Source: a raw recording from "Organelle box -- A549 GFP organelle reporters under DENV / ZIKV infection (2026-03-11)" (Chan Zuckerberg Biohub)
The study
Live A549 human lung adenocarcinoma cells, each well carrying one GFP-tagged organelle marker, were imaged in 3D every 6 h on a spinning-disk confocal, either uninfected (two replicate wells) or infected with Dengue or Zika virus.

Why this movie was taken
It is one field of many in a systematic collection and was not chosen for what it shows. It comes from Dengue well C4 (9 fields with this marker); comparison fields come from Zika well D4 and uninfected wells A4 and B4. Left panel: GFP-tagged RPL36, a marker for ribosomes, as a maximum projection that may not span the cells' whole depth, shown reduced in size with gamma 0.7 and fixed contrast; the brightest parts can saturate. Right panel: label-free phase of the same field, one plane, reconstructed from brightfield. Scale 0.353 µm per pixel. There are only 4 frames, at 0, 6, 12 and 18 h after the first; filming began a few hours after virus was added, dose not given. No channel reports which cells are infected. Cells can move, divide or detach unseen between frames. Bleaching, drift and focus are uncorrected. Fields of one well may overlap and are not independent replicates.

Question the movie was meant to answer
Do the distribution and brightness of the RPL36 reporter, and the cells' number and shape, change over 18 h in a Dengue-exposed well, and does any change differ from uninfected or Zika wells?

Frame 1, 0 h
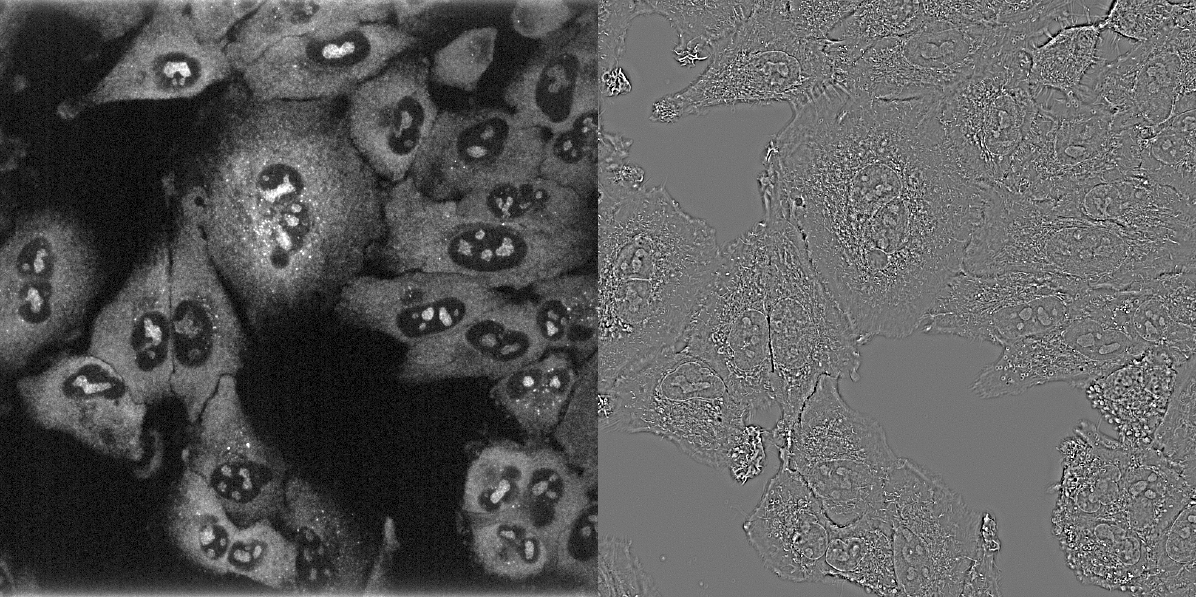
These A549 cells are building ribosomes and using them, and tagged RPL36 marks both ends of that pathway. RPL36 is a protein of the large (60S) subunit: made in the cytoplasm, it is imported into the nucleus, joins pre-ribosomes around new rRNA in the nucleolus, and returns to the cytoplasm within exported subunits. The frame fits this route: nucleoli are brightest, the nucleoplasm is dark because little RPL36 lingers there, and the cytoplasm carries a diffuse signal from ribosomes too dense to resolve, perhaps with some unassembled protein.

Dengue's RNA genome is translated by host ribosomes at the ER, and in other work infection represses host translation. The experiment asks whether ribosome distribution, nucleolar form or cell survival shifts as infection proceeds.

A few hours after exposure, most cells are spread and attached in a patchy monolayer, with large, irregular nucleoli consistent with active ribosome production. A very large cell appears to hold two nuclei, not unusual in this cancer line, and has perinuclear puncta, possibly lysosomes or reporter aggregates. One of two adjoining cells has dimmer nucleoli, so reporter level or assembly already varies. A few compact, granular cells or fragments may be stressed, but nothing here identifies infection.

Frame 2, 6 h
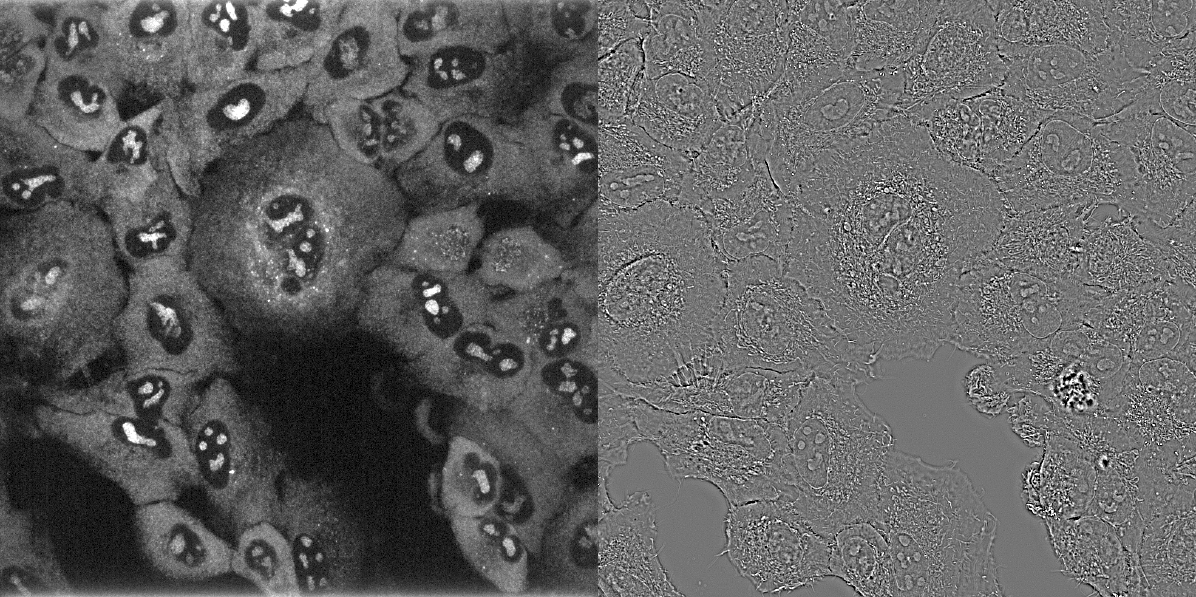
The monolayer is closing up while ribosome production appears to continue. Cells have filled the space on one side of the giant binucleate cell, and RPL36-bearing cells now cover about three quarters of the field against three fifths at 0 h; the gap below it stays open. Spreading, migration and some division probably all contribute, though six hours unseen hides individual paths. Nucleoli remain bright and lobed in dark nucleoplasm, so there is no widespread nucleolar collapse or leakage of RPL36 into the nucleus.

The giant cell keeps almost the same nucleolar shapes: its nucleoli are stable assemblies even though their ribosomal proteins normally turn over. Its perinuclear puncta and a round RPL36-poor lobe beside one nucleus were both there at 0 h. Its cytoplasm is dimmer, perhaps from thinning, bleaching or focus rather than ribosome loss.

A division has just finished nearby. Two small cells lie side by side, each with a speckled RPL36 patch where a nucleus should be, and phase shows a compact bright spot between them, probably the midbody. They are probably daughters rebuilding nuclei and nucleoli in very early G1. A coarse, high-contrast body in phase lies over attached cells near the gap without matching RPL36, probably a dying cell or debris. None of this yet points specifically to Dengue.

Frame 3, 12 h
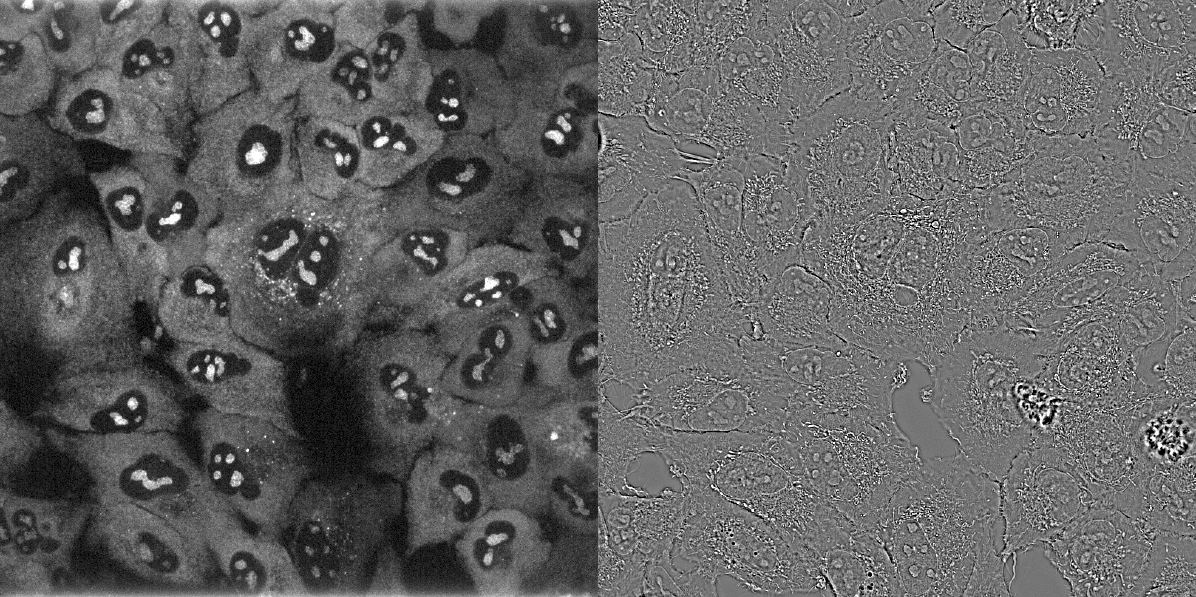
The monolayer nearly closes its gap while ribosome assembly and division appear to continue. Bright, lobed nucleoli remain in almost every clear nucleus, so no field-wide nucleolar stress or shutdown is evident. As neighbours crowd in, the giant binucleate cell narrows and its RPL36 evens out: cytoplasm farther from the nuclei is brighter, but that beside them is no brighter than at 6 h, so thickness and focus remain as likely as any change in ribosome content. Its puncta stand out more strongly beside the nuclei, as lysosomes would, though reporter aggregates remain possible.

Several nuclei carry rounded, RPL36-poor lobes. A cell recognisable by its four nucleoli has gained a slightly greyer one, while the giant cell's has been there since 0 h. These could be nuclear blebs, micronuclei or adjoining compartments that exclude ribosomes. In other work, Dengue gathers ER into perinuclear replication compartments (PMC10754076), but uninfected wells also contain lobed nuclei, so the lobes are no sign of infection.

The two daughter-like cells are no longer identifiable; nearby cells have normal nucleoli, compatible with recovery after division. At the field's edge another cell has rounded up, with smooth RPL36, no bright nucleoli and fibres anchoring it to the substrate, so it is probably mitotic. Two compact, coarse bodies in phase suggest isolated deaths.

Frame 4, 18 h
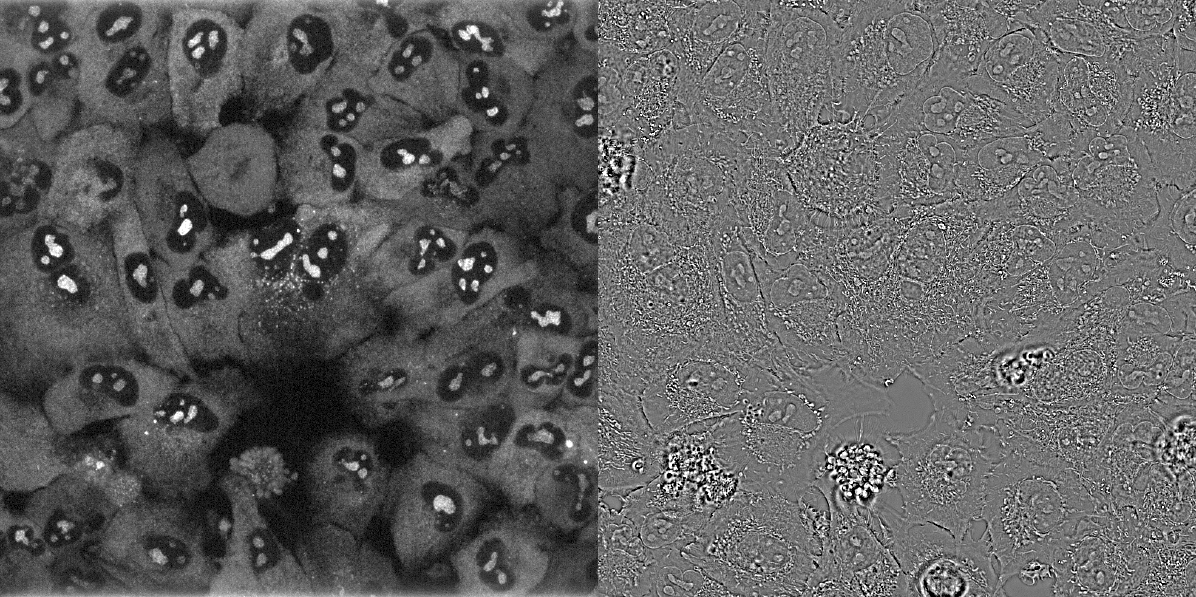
Division and death now appear side by side, while surviving cells keep assembling ribosomes. Just above the giant cell, a rounded cell carries smooth RPL36 signal without nucleoli, and phase shows fibres radiating from its edge. Across its middle runs a faint RPL36-poor bar about 10 µm long, as expected for a metaphase plate seen edge-on: condensed chromosomes exclude ribosomes, which mix through the rest of the cell once nucleoli and nuclear envelope come apart.

At the gap edge, a shrunken cell has broken into blebs, as in apoptosis, and a second disintegrating body holds bright RPL36 clumps. Coarse, compact bodies in phase have risen from two to about five, some without matching RPL36 because they probably lie above the imaged depth. The four-nucleolus cell can no longer be identified nearby; it may have died or moved. Dengue could contribute, but so could crowding or imaging stress.

The giant cell keeps its nucleolar shapes and dark lobe, so that lobe is stable rather than a passing bleb. A large neighbour shows two clear nuclei, as it did at 0 h: it is a second lasting binucleate cell, whose nuclei cytoplasm partly hid at 6 and 12 h. Bright nucleoli elsewhere argue against general ribosome-assembly failure.

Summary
RPL36 made in the cytoplasm enters the nucleus, joins large ribosomal subunits in the nucleolus and returns with them to the cytoplasm. Its steady pattern here of bright nucleoli, dark nucleoplasm and diffuse cytoplasm fits that route, although still images cannot measure its rate. At 0 h, spread cells leave wide gaps around a giant binucleate cell. By 6 h and 12 h they fill most of the space; nuclear profiles rise from about 32 at 0 h to about 50 at 18 h, a rough count that mixes division with migration. Division is seen as a probable daughter pair rebuilding nuclei at 6 h, a rounded cell at the field's edge at 12 h and a cell with a metaphase-like plate at 18 h. Death rises too: coarse, compact bodies in phase go from about one at 6 h to two at 12 h and five at 18 h, when a blebbed cell at the gap edge looks apoptotic. Surviving cells keep bright nucleoli throughout.

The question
This movie answers the question partly. All four frames show RPL36 keeping its nucleolar and cytoplasmic distribution, so there is no field-wide nucleolar collapse or ribosome loss. Typical cytoplasmic brightness drops slightly by 18 h, but it drops as much or more in three uninfected fields and one Zika field, so bleaching or crowding is likelier than virus. Cell number rises and cells become more crowded in every field compared. The clearest difference is death: strongly contrasting compact bodies appear at 12 and 18 h here and in the Zika field, but not in the three uninfected fields. This is suggestive only, because the uninfected fields are sparser and a second Dengue field, equally crowded at 18 h, has almost none. Translation could fall without changing RPL36's location; in other work Dengue represses it in A549 cells too (PMC5225315). Infected cells are unmarked, so no change can be assigned to Dengue.

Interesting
1. The giant cell's perinuclear puncta persist for 18 h and stand out more at 12 and 18 h, probably as lysosomes receiving ribosomes (ribophagy) or reporter aggregates. A large uninfected cell with more than one nuclear profile has similar puncta, so they need no virus. Their presence is fairly certain, their identity is not. LysoTracker or LAMP1 co-imaging, with autophagy blocked, would separate these.

2. RPL36-poor lobes adjoin several nuclei; the giant cell keeps one from 0 to 18 h, and another cell gains one by 12 h. Lobed nuclei also occur in uninfected fields, so they are probably nuclear lobes, micronuclei or vacuoles rather than viral compartments. I am unsure whether they become more common. A DNA dye, lamin staining and dsRNA or NS3 staining, counted in uninfected wells too, would identify them.

3. The giant cell's nucleoli keep recognisable elongated and rounded shapes for 18 h without visible division, and a large neighbour also stays binucleate. This suggests a long interphase, perhaps polyploid or arrested cells with chromatin-anchored nucleoli. I am fairly sure of the persistence but not the cause. DNA content, EdU and p21 would test arrest; FRAP of RPL36 would test exchange within stable nucleoli.

